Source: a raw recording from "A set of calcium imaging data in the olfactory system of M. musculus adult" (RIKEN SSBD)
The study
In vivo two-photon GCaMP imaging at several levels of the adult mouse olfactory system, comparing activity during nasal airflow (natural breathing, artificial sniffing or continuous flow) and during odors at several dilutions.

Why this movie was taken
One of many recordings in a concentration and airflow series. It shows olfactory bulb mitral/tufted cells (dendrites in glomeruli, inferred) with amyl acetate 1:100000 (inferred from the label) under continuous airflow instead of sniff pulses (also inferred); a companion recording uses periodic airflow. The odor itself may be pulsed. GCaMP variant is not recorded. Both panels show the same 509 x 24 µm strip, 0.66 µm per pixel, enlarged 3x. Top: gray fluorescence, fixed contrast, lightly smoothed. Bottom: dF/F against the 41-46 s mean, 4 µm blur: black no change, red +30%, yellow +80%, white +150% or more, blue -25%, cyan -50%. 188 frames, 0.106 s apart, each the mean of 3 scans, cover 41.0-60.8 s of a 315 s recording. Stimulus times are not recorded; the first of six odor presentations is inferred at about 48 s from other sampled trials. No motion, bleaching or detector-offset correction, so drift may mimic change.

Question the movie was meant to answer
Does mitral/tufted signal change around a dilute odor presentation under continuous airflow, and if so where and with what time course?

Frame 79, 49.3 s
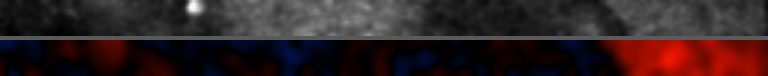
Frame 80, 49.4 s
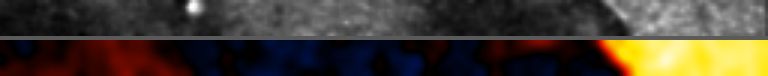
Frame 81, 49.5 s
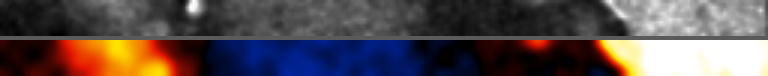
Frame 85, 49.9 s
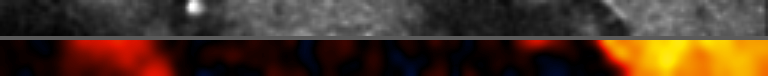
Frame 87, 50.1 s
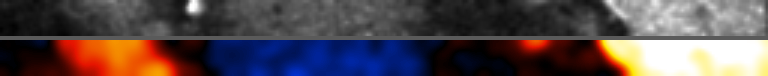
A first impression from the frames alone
Brief suppression follows the second glomerulus more closely than the larger, earlier far-end response. Frames: at 49.4 s the far-end tuft is already near +100%, yet the bright glomerulus is only slightly low. It falls to about -11% at 49.5 s, when the second glomerulus ignites. This repeats: little change at 50.0 s with the far end near +110%, then about -12% at 50.1 s as the second glomerulus fires. At 49.9 s it is back at baseline while the far end is still near +60%. The dim tissue beside it does not dip, which argues against a detector undershoot. Inference: either inhibition comes mainly from the second glomerulus, or inhibition from the far end takes about 0.1 s. A fall of about 9% in one frame also implies substantial tonic calcium that clears quickly.

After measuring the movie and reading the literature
Airflow-driven glomerulus is briefly suppressed by odor
When a faint odor excites two spots in a mouse's olfactory bulb, a third spot between them, apparently driven by airflow, dims with each odor pulse; one recording ties the dimming to the smaller responder, but a second ties it better to the larger, earlier one.

The question is which of two odor-excited glomeruli goes with the brief dimming of a third, bright one between them. First the limits: nothing here manipulates a neuron, no axon signals or blank trials are available, and only two presentations (four odor pulses) could be examined. Cause is therefore untested.

The dimming is real. It occurs on 4 of 4 pulses. In the main movie the center falls from -2.5% at frame 80 to -11.0% at 81 and -16.1% at 82, recovers by 85, and reaches -16.0% at 88. Odor-free dips reach -11.6%, without second-glomerulus firing, so smaller ups and downs are part of its normal behavior. Drift is at most 0.3 enlarged pixels, and neither dim tissue nor a bright cell dips. The display averages three scans: that cannot make a dip in one glomerulus only, but it blurs lags below about 0.1 s. The strip shows few glomeruli, so the far end may stand for many unseen ones. Color clipping hides far-end peaks; unclipped gray values were used for those.

The reader's closer match to the second glomerulus holds in 1 of 2 movies. In the main movie it gives r=-0.83 against -0.76 for the far end, and thresholding keeps that order. A delayed far-end model fits about equally, with more freedom.

The companion, with periodic airflow, reverses the order. Here the center follows each sniff, so its ongoing signal appears largely airflow driven. Two pulses excite the far end equally while the second glomerulus drops to a third; the center loses 24.5% and 26.1%, or 25.6% and 25.3% with an assumption-free sniff template. Loss starts before the second glomerulus has risen far. Far-end signal explains 91% of the loss, the second glomerulus 57%, or 82% if given a threshold, which must then differ threefold between movies. A ratio measure narrows the gap (78% versus 58%) without reversing it.

I therefore put 75% on suppression that tracks the far end or a wider early input, and 17% on the second glomerulus as main source. The reader's alternative, a far-end effect with about 0.1 s delay, is the better half of its inference. Calcium lags spikes by 75-100 ms, so the delay is not a synaptic time. Lateral inhibition fits known results: early glomeruli suppress later ones within tens of ms. Reduced sensory drive fits too.

The nearest opened paper is PMC12236928; what is left is one more example, in an apparently airflow-driven glomerulus. The likely source paper could not be opened, so whether it plots this is unknown.

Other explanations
1. Inhibition mainly from the second glomerulus (about 17%). For: best match in 1 of 2 movies. Against: companion pulse 2, early onset. Letting it saturate raises its companion R2 to 0.77, and a threshold to 0.82, still below far (0.92); the fitted threshold differs threefold between movies (gray +40 versus +120). When it sits at +36% with far low (main frames 94-101) the center averages -0.4% (8-frame null SD 1.4); such weak activity could be below threshold. 
2. Reduced sensory input, by the odor on that receptor type or by altered airflow (about 30% as the site of suppression). The center follows airflow. Untested. 
3. Both responders, or unseen glomeruli, contribute together (the remainder, not separable from the best explanation): adding the second glomerulus to far raises companion R2 only from 0.904 to 0.918. 
4. Spontaneous fluctuation alone (about 3%): dips of -8.5% at frame 73 and -6.0% at 78 precede the odor response and could deepen the main dips, but not give 4 of 4 pulses with about 10 residual SDs in the companion. 
5. Detector artefact, motion or averaging alone (about 2%).

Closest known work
Nearest, PMC12236928 (passages opened): early-activated glomeruli suppress mitral/tufted cells of later ones, from about 30 ms and for over 180 ms. Same: suppression shortly after an early strong responder. Differs: optogenetic probing of daughter cells. Left as new: only an example in an apparently airflow-driven glomerulus, in two presentations. 
PMC6367436 (opened): strong lateral inhibition comes from about 5% of surrounding glomeruli, with no distance dependence up to 1 mm. Differs: electrophysiology with light spots. 
PMC6597857 (opened): inhalation-linked odor suppression in 9% of mitral and 2% of superficial tufted cell-odor pairs; cites Economo 2016 (not opened). Differs: single cells, no neighbor timing. 
PMC13116878 (opened): glomerulus-specific basal activity, partly airflow driven, allows graded decreases. Differs: slow ratiometric imaging. 
PMC7378796 (opened): sniff-locking; calcium lags spikes by 75-100 ms. 
PMC7335155 (abstract only): antagonism in sensory neurons, background for rival 2.

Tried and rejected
Main movie: linear regression cannot separate the responders when both are included (R2 0.69-0.70). Surrogates there reject an instant linear far effect (2%) but not a one-frame-delayed one (39%); second-glomerulus truth also fits (76%). Companion surrogates reject linear second-glomerulus truth (0.00 as rounded) but did not test a thresholded one. No stable rhythm in the main movie. A worry that shared sniff phase inflates the companion correlation was tested and not borne out (far -0.95 before, -0.96 after removing it). A ratio model weakens far (0.78) more than the second glomerulus (0.58). Gray percentages serve for shape only; color decoding has a median residual of 0.7 for the center, poorer at palette ends.

